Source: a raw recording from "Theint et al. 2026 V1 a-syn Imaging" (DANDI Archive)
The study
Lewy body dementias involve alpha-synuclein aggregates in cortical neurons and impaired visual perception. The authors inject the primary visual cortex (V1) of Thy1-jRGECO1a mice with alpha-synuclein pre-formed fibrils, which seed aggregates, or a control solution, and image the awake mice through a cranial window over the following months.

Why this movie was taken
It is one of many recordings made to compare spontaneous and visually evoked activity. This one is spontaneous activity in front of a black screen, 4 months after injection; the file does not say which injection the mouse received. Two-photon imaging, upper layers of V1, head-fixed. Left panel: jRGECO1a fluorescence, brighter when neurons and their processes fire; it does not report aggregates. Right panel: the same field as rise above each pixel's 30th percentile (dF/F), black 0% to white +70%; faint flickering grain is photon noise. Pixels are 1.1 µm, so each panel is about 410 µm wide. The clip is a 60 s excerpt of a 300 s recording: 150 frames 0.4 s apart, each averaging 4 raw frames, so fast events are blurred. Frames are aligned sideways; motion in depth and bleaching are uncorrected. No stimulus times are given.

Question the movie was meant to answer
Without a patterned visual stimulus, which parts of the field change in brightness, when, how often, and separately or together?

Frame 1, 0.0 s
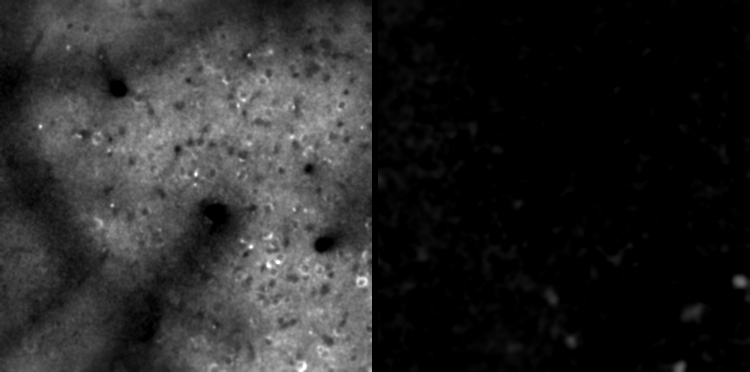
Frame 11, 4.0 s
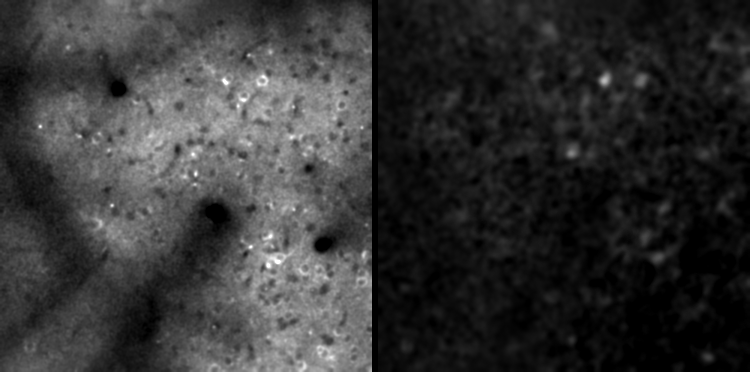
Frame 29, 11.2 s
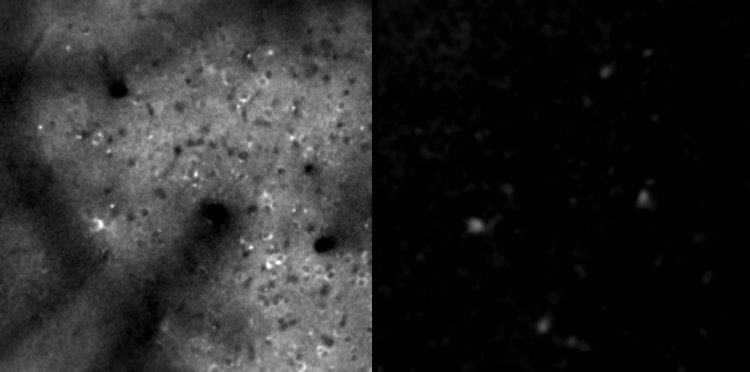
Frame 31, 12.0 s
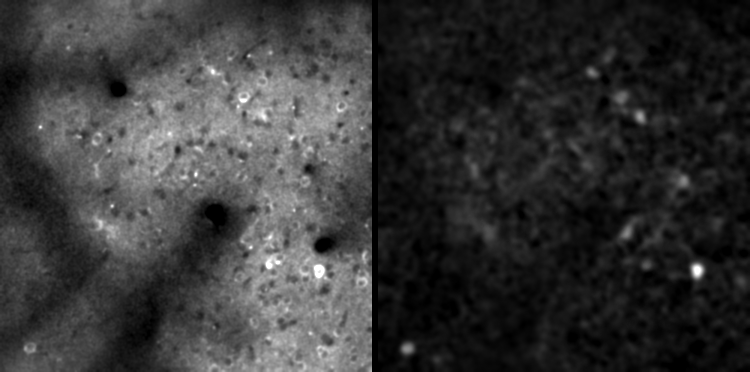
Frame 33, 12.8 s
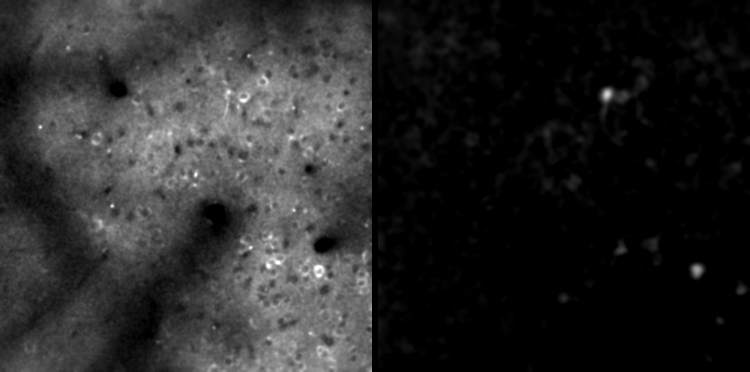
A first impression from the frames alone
Nearly the same constellation of raised somata returns in several quiet, near-blank frames. Seen: at 50.8 s and 59.6 s, about 9 s apart, the dF/F panel shows almost the same five spots in the same places (two in the upper field, two in the lower field, one at the lower border) over a nearly blank background. The lower three also stand out at 0.0 s and 15.2 s, and several of the five are raised at 30.0 s. The notes treat these cells one at a time and do not link the frames. Inference: either the brain settles repeatedly at one depth where these cell bodies are best focused, so resting brightness passes for activity, or a small fixed ensemble stays active when shared drive is low. The match of cell outlines between 0.0 and 59.6 s, and the depth shift noted near 30.0 s, favour depth. If so, some of the counted transients are plane signatures rather than firing, which matters for the study's activity rates.

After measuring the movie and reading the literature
Four scattered neurons repeatedly brighten together, probably by firing
In one minute of recording from a mouse's visual cortex, four cell bodies up to about 350 µm apart brightened together in 6 of 9 episodes, most likely because they fired together, although small focus shifts were not fully ruled out.

What could not be tested comes first. There is no z-stack, inert colour channel, raw 10 Hz data, behaviour or injection identity, and only 60 of 300 s, so neither depth nor cause can be settled.

The resemblance between 50.8 and 59.6 s is real: the two patterns correlate at 0.67, above the 99th percentile of frame pairs (0.44; quiet pairs 0.46). Two parts of the description change. Four of the five spots belong together; B is mostly independent. The group has 9 episodes in 60 s: all four cells exceed 8% in 6, three in 2 and two in 1. Coupling holds in the first 65 frames, which exclude those used to choose the cells (partial r 0.49, p<0.001). Nor are episodes shown to belong to quiet periods: one count leans that way (10 of 21 high frames in the lowest third), another the opposite (4 of the 30 quietest frames against 6.5 expected), and the largest event occurs in high activity.

Repeated focus shifts are less likely than firing, but some measurements favour them. Surroundings match the median less well in events for C and E, 2 of 4 cells. Never-active pixels predict the group (0.39), the depth index correlates weakly (0.29, null 0.19; 0.17 with ring-subtracted traces), 2 of 15 vessel-hole measures exceed the null while also tracking mean activity, and one time course carries 83% of the traces' power. Against depth, D rises over 0.8 s and decays over 1.2-1.6 s, A's ring comes and goes among unchanged neighbours, the index rises in 6 episodes and falls in 3, and coupling persists (0.58) after removing mean signal, index and nine vessel-hole components. I put co-firing as the main cause at about 80%. C and D may share a source; A, D and E remain coupled without C.

Processing is unlikely to have created it. The co-variation is in the linearised fluorescence panel as well as in dF/F. Percentile baselining and smoothing act locally, so they should not couple cells 50-350 µm apart; averaging 4 frames blurs timing and could merge brief sequential events. The display makes the group conspicuous in blank frames, and the 60 s excerpt leaves longer recurrence unknown.

Comparable groups exceed chance in 4 of 5 other movies. The nearest paper opened, PMC8376248, already reports spontaneous ensembles in awake mouse visual cortex; only this instance is new. The source paper was unreadable. For these four cells, the worry that transients are mainly plane signatures is weakened, not eliminated.

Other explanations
1. Repeated return to one depth (first reader's preferred reading): about 12% as main cause, more likely as a minor contributor. For: the measurements listed as against in the best explanation, plus a broad 'inert' mask that predicts the group at 0.87 (it predicts mean brightness at 0.90, so it is not inert). Against: calcium-like time course, inconsistent index direction (6 up, 3 down of 9), first and second vessel holes and the third hole's similarity pass (13 of 15 measures null), coupling survives removing them. The index sees only the direction of one plane.
2. Ensemble specific to low shared drive: about 5%. For: 10 of 21 high frames in the lowest third (7 expected). Against: 4 of the 30 quietest frames raised against 6.5 expected; the largest event is in high activity.
3. C and D are one neuron or share out-of-focus light (about 25%, for that pair only): r 0.87 at 52 µm, both in a dim zone by a vessel; against, 11 and 41% at frame 150. A/D/E remain coupled without C.
4. Chance overlap among 102 spots: rejected for this group (p<0.001); it is one of 5 such groups found in the main movie by a detector that did not include E.

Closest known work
Nearest, opened (passages): PMC8376248. Two-photon imaging of layer 2/3 pyramidal cells in awake mouse visual cortex finds coactive ensembles in spontaneous activity, more than in shuffled data. Same: area, awake state, spontaneous recurrence, shuffle control. Differs: GCaMP, blue screen, no fibril injection, tracking over weeks, multiplane. Left as new: only the instance in this jRGECO1a recording; no new principle.
Opened (passages): PMC8643497. Fibril-seeded mice, somatosensory cortex; pairwise correlation unchanged when stationary, raised during whisking. Same: fibril seeding, cell-pair correlations. Differs: striatal injection, area, indicator.
Not opened (abstract): PMC7318612, z-motion artefacts in awake imaging and their correction with a reference volume and vessel marker.

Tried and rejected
- Broad 'inert' mask as depth test: it carried mean brightness (0.90) as well as the group (0.87), so not inert; replaced by never-active pixels, local annuli and vessel holes, which did not all come out null.
- Earlier PCs: |r| with the group up to 0.44 (inert) and 0.57 (dark pixels), image similarity -0.39; these masks contain neural signal, so they are not decisive either way.
- Unmasked annuli replaced by annuli with neighbouring active spots removed; C and E still fall.
- First ensemble test and thirds count matched E to a wrong spot; redone.
- My first draft misquoted frame 23 (A/C/D/E are 7, 27, 43 and 1%) and called the group about every 10 s; the count is 9 in 60 s.
- Residual sideways shift: r 0.05 and 0.14, not a cause. Saturation: 0.05% of left-panel pixels.
- Same cells in the gratings movie: plane differs (fine-structure r 0.60).

